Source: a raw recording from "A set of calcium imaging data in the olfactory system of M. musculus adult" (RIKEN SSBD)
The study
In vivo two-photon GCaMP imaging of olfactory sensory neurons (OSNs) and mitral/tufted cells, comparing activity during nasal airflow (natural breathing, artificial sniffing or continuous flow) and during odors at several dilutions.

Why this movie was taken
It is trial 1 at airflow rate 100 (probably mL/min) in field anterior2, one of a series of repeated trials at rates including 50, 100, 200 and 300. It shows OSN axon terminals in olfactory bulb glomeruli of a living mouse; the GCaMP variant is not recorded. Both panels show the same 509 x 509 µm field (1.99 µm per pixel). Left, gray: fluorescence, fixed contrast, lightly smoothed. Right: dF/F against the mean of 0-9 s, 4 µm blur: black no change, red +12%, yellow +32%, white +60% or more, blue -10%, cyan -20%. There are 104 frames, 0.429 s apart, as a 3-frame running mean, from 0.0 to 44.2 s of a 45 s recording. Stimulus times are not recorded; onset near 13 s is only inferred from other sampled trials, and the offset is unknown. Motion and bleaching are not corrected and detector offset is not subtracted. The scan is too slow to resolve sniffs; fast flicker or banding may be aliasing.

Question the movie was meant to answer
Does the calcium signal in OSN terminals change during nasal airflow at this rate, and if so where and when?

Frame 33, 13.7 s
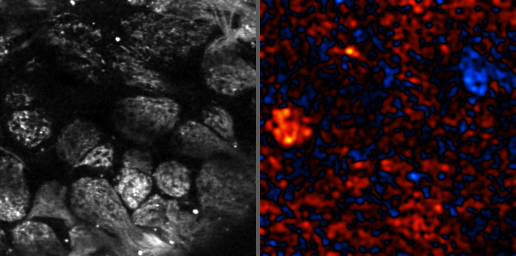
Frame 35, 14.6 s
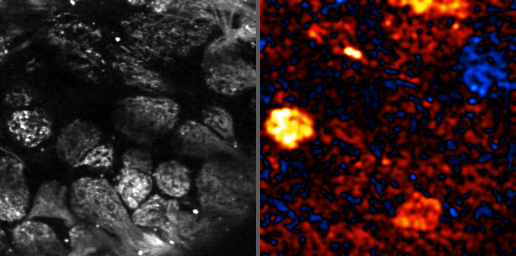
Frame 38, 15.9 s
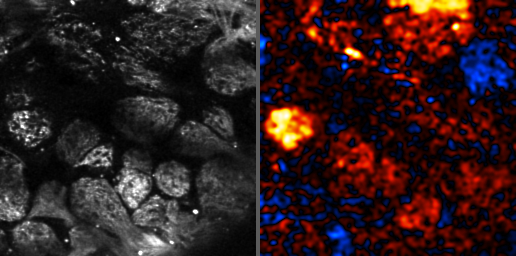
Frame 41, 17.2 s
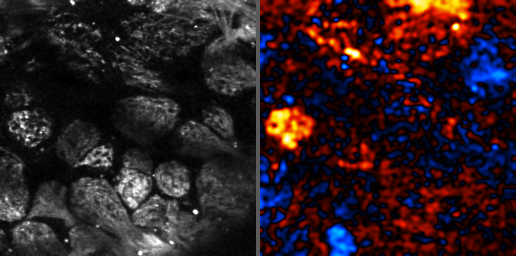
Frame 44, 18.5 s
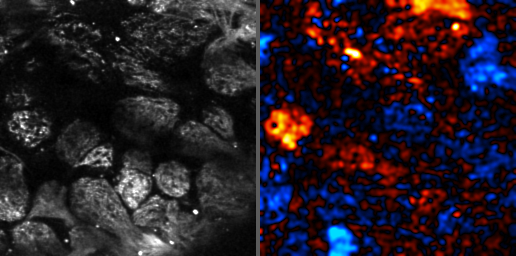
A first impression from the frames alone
A compartment-wide deficit that outlasts the airflow responses by several seconds. Seen: this glomerulus sinks from about 13.3 s, reaches -10 to -11% across the whole compartment, stays low through 28.8 s when the excited channels have mostly ended, then recovers over about 29-36 s. The lower-edge compartment recovers several seconds earlier. The notes say it dips less in repeats and then often climbs well above baseline. Inference: two opposing processes may overlap, an early suppression and a late excitation, with their balance varying between trials. A slow off-type response of a sensory channel would be unusual for OSN terminals.

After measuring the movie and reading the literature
One smell channel rises after airflow stops
In one mouse, a single cluster of smell-nerve endings dipped about 15% during nasal airflow in one of six trials, and in three of the other five trials it instead rose 25 to 60% once the airflow responses were ending; what causes either change is untested.

Tests that would settle cause (sham trials without flow, logged valves, randomised rates, naris occlusion, a calcium-insensitive reference) are not available here. What follows concerns one glomerulus in one mouse over six trials.

The large glomerulus below the converging fibres falls in this trial to about -16% at 20-25 s, is still -13% at 26-29 s when most excited signals have ended, and is back by about 30-36 s. The fall fills the compartment (93% of pixels), both halves agree, and the colour panel shows it independently. Movement and texture changes are too small to produce it. The lower-edge glomerulus recovers several seconds earlier. The first reader's description holds.

Its meaning is weaker than proposed. The glomerulus started high and was already falling before flow; linear extrapolation of that decline almost reaches the observed level, exponential does not. Because dF/F is taken against 0-9 s, such a baseline deepens the dip. The deep dip is seen in 1 of 6 trials; the other five show 1-5% after control correction, close to reference scatter. There is no late overshoot in this movie: +3.5% against +1.2 to +6.7% in reference glomeruli.

The stronger result is a late rise in 3 of 6 trials (100_2, 100_3, 50_3): +25, +29 and +58% at 36-42 s, with references between -5 and +6%. It starts within about -0.7 to +2 s of the end of the slowest excited response, and builds for about ten seconds. It is absent at 200 and 300. The mid-to-late change falls with rate (rho -0.94, exact p 0.017), but a plainer measure gives rho -0.82, p 0.067, and only one trial each was seen at 50, 200 and 300. The axon neck rises too, while fibres further away do not, which favours an axonal signal without excluding optical spread.

I infer a sensory population whose tonic drive changes around flow, perhaps through something that flow removes and still air restores. That mechanism is untested. Fixed suppression with rebound does not fit, since the biggest rise follows almost no dip. Spontaneous change, unknown trial order and late contaminant odor remain open. The reader's two processes are thus partly supported: late excitation is clear in three trials, early suppression is not secure.

The probable source (Iwata et al. 2017) could not be read. The nearest opened paper, PMC6768483, reports OSN glomeruli activated after odor removal by returning vacuum flow, with mild dorsal suppression. The slow rise as flow ends is what remains unreported in what I could read.

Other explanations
1. Decay of an elevated baseline explains most of the 100_1 dip (0.4). For: highest start of the six trials, falling before flow; the tail of a late rise from a preceding trial would look like this. Against: slope steepens near 12 s, the level falls below that of the other rate-50, 100 and 200 trials (28.0 against 30-31), and it recovers after flow.
2. Presynaptic or lateral inhibition from excited glomeruli (0.15). For: excited neighbours in every trial. Against: dip is not deepest when excitation is strongest (300_3), and it outlasts it.
3. Receptor-level inhibition by something in the airstream, followed by rebound (0.15). For: OSN inhibition is cited as known. Against: the largest rise (50_3) follows almost no dip.
4. Spontaneous slow fluctuation or anaesthetic state (0.25). For: rise in only 3 of 6 trials, unknown order, no sham trial. Against: three rises start at 25-28 s, and none appears before 13 s.
5. Motion, focus, bleaching or vascular absorption (0.07). Against: shifts tiny, texture stable, one glomerulus. In 300_3 the x-shift reaches 0.4 px and the post-flow dip (-12%) is shared by another glomerulus (-16%), so it is not counted.
6. Room odor or odorant left in tubing arriving late: cannot be excluded.
(Rivals 1 concerns the dip, 4 and 6 the rise; the values are not exclusive.)

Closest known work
Nearest opened: PMC6768483 (passages read). OMP-GCaMP6f mice; some ventral-lateral OSN glomeruli respond after odor removal, traced with clean air to flow/pressure change when vacuum returns; dorsal bulb shows mild suppression by intermediate pressure changes. Same: OSN terminals, clean flow, post-stimulus activation, mild dorsal suppression. Differs: there the rise follows flow returning; here it starts as flow responses end and builds for about 10 s. Left as new: only that slow rise, in one glomerulus, 3 of 6 trials.
PMC13116878 (passages read): glomerulus-specific basal activity depends partly on OSN firing and airflow; differs in 40-80 min plugging, mixed labelling, no off rise.
PMC13066794 (passages read): seconds-long OFF responses in mitral/tufted cells; says OSN activity largely ceases after odor offset and cites OSN inhibition. Differs: postsynaptic, odor.
PMC7335155 (passages read): antagonism in OSN terminals and somata; odor mixtures.
PMC11021479 (passages read): suppression in cortical feedback boutons, not OSN.
PMC9352350 (passages read): odor tuning, nothing comparable.
Inagaki, Iwata, Iwamoto, Imai 2020 (inhibition in OSNs): not returned by search 25, NOT opened; a lead from its title and citations.
PMC5186757 (abstract only): cockroach OFF receptor neurons respond to falling concentration.

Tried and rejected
Motion/focus (rejected for the main movie). Local background subtraction (dip unchanged). Field-wide drift (reference compartments, checks: does not explain the dip or the three rises, but fully matches the final level in the main movie and 200_3). Compartment heterogeneity (halves agree). Display colour mapping (independent gray and colour panels agree). Simple inhibition-rebound (largest rise follows almost no dip). Dip graded by rate (rho -0.39, p 0.44, a check: none). Rate trend of the rise: sensitive to the measure (p 0.017 or 0.067). Pixel correlation of dip and late change: inconsistent (0.47, -0.04, -0.02, -0.12, 0.20, 0.57). A formal suppression-plus-excitation fit was not made: six trials without valve times cannot separate the terms. The 3-frame running mean blurs timing by about 0.4 s and cannot create changes lasting over 10 s; no projection is involved. dF/F against 0-9 s does matter: an elevated, falling baseline in 100_1 deepens the apparent dip. Bleed-through to the axon neck and slow focal drift limited to one glomerulus cannot be fully excluded.

